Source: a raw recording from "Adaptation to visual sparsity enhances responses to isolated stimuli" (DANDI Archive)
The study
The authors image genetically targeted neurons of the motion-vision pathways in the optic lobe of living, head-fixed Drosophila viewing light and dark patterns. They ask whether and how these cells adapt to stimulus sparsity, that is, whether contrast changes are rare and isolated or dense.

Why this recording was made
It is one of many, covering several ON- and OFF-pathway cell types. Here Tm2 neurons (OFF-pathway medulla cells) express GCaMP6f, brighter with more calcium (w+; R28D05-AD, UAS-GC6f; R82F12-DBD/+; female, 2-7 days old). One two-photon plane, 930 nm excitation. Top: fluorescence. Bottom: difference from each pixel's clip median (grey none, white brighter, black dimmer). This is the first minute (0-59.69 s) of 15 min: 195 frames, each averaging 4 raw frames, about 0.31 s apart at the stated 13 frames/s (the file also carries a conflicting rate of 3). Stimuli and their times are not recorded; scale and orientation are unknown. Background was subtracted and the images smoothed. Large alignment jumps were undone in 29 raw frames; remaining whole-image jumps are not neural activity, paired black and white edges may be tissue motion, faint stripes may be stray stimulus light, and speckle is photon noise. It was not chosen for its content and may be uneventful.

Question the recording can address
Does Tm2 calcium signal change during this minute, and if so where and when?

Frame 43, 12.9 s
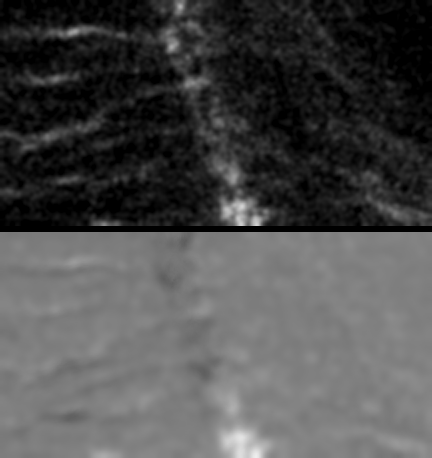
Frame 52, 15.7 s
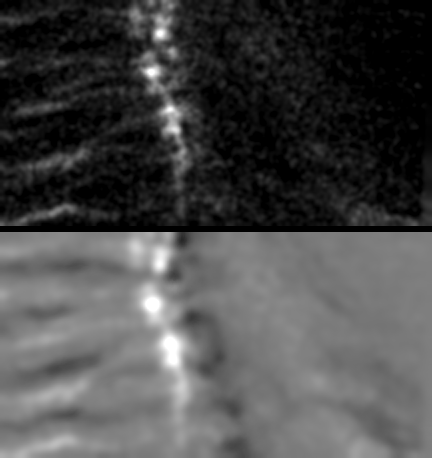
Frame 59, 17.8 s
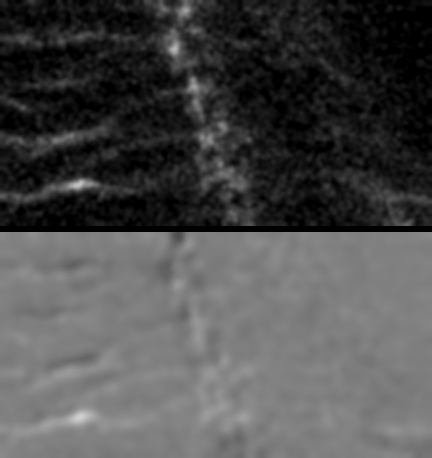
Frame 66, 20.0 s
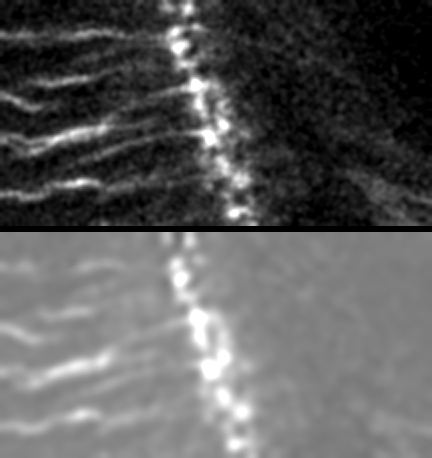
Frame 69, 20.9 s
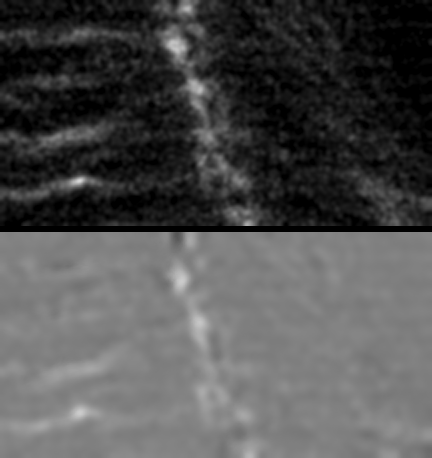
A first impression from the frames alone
The small 'local' rises may form a weak, slow near-to-far progression that repeats each cycle, about ten times slower than the strong sweeps. Seen: the near end is active at about 9.2-10.5 s, the middle junction at 11.4-11.7 s and the far end at 12.9 s. The same order appears as near 21.5-22.5 s, middle 23.7 s, far 25.2 s; then near 33.8-35.1 s, middle 34.8 s, far 36.6 s; then near 45.8-47.7 s, middle 48.0 s, far 49.2 s. The notes read these as independent local inputs, but the recurrence at roughly 12 s suggests part of them is tied to the cycle. Inference: a second, weaker or slower stimulus feature, a return movement of the pattern, or cycle-locked tissue drift could each do this. Weak points: the far step at 12.9, 25.2 and possibly 49.2 s may just be the start of the next fast sweep, the near end reactivates at 36.3 s, and some frames contain paired edges.

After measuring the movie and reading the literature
No reliable slow wave between fly visual responses
Small calcium flickers between strong visual responses in a fly's Tm2 cells are real, but a slow repeating drift from one end of the tissue to the other is not established: it appears reliably only when the start of the next strong response is counted as its last step.

What could not be tested comes first: stimulus times are absent, only four quiet intervals in one fly were available, the proposed 15-min fold was impossible, and the source paper could not be opened. One test variant also leans towards the claim, as given below.

Tm2 cells are columnar, so a pattern crossing the eye should cross the medulla band. The first reader proposed that, besides fast far-to-near sweeps, weak rises creep near to far over 3-4 s in each 12.3 s cycle.

I re-registered the movie and built a band kymograph. The strong events alternate. Four of four (44, 84, 124, 163) run far to near in 0.3-0.4 s; of the other five, three clearly run near to far, one weakly, one is flat. A Tm2 and a Mi1 fly show the same times and alternation. A direction-reversing stimulus is my inference; if right, the 'return movement' is already a fast event.

The weak rises are real: quiet SD 0.17-0.23 against 0.10-0.14 noise. Their order is not established. Near-mid-far peaks are in strict order in 0 of 4 intervals, and the position-by-time statistic is positive in 2 of 4 (p=0.54).

Against me, removing the first three frames after each strong event makes it positive in 4 of 4 (p=0.049, uncorrected, best of 12 windows); removing one end frame as well gives 3 of 4 and p=0.13. Cycles 1 and 2 are positive in every window. The test detects 96% of injected 0.2 dF/F progressions but only 69% at 0.1, so a small effect could escape.

The far step largely makes the sequence. Two of four far steps (43, 83) are the next sweep's onset, frame 161 is ambiguous, and only 119-121 is a clear separate rise. Admitting two onset frames turns all four cycles positive. The sweep begins at the far end, so 'far last' follows automatically.

Could processing produce it? Four-frame averaging to 0.31 s makes a sweep front look like a separate far-end step, and picking stills out of 195 frames invites linking unrelated rises. A single plane cannot exclude focus change; in-plane shifts correlate weakly with signal.

It repeats in 0 of 2 testable flies (p=0.97, 0.69). Nearest opened paper is PMC8371135, on bar responses in Tm2 and its neighbours; it leaves nothing new to claim here. I conclude that the small rises are seen, their cause is untested, and the repeating progression is not supported.

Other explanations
1. A real weak slow progression (stimulus feature, return movement or intrinsic), about 10%. For: cycles 1-2 positive in all 12 windows; 4 of 4 in one trimmed window. Against: full-window 2 of 4, end-frame dependence, 0 of 2 other flies, quiet-pattern correlation with them only 0.12 and -0.10.

2. Cycle-locked tissue drift or focus change giving an apparent order, about 10%. For: image-match score correlates 0.55-0.65 with brightness in bins 1-5, though bright frames also match better; frames 49-55 carry a 20-27 px residual jump and 138-142 are dim and poorly matched. Against: in-plane shifts correlate weakly with bins (|r| up to 0.26). Out-of-plane motion was not measurable.

Within the main explanation, not exclusive: independent local Tm2 activity (spontaneous or stimulus-driven), and uneven decay after the preceding event. Neither could be tested without stimulus logs.

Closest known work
PMC8371135 (opened, selected passages) is the nearest. Same: in vivo two-photon calcium imaging of Tm2 and other OFF-pathway cells with positionally confined bar responses, including ON receptive fields for Tm2. Differs: bars flashed in pseudo-random positions; no slow quiet-interval progression in the passages read. Nothing is left as new here, since the progression is not established.

PMC13211874 (not opened, abstract opening only): feedback inhibition upstream of T4/T5; a different subject. A limited search found no paper on slow travelling activity in adult medulla columns.

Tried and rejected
- Tests that could not be run: folding all 15 min, alignment to stimulus times, out-of-plane motion.
- Interaction statistic in 12 windows for the main movie and 4 for each comparison movie; centroid slopes (2 of 4 positive); lag correlations (flat or several peaks in the main movie); cycle correlation.
- The complementary intervals (other half-cycle): main movie null (p=0.40). rec_16123763 drifts the opposite way, far to near, in 4 of 4; not followed up.
- Poorly matched or strongly shifted frames, including 49-55 and 138-142, were left out.
- The first registration attempt failed on a library argument and was redone.

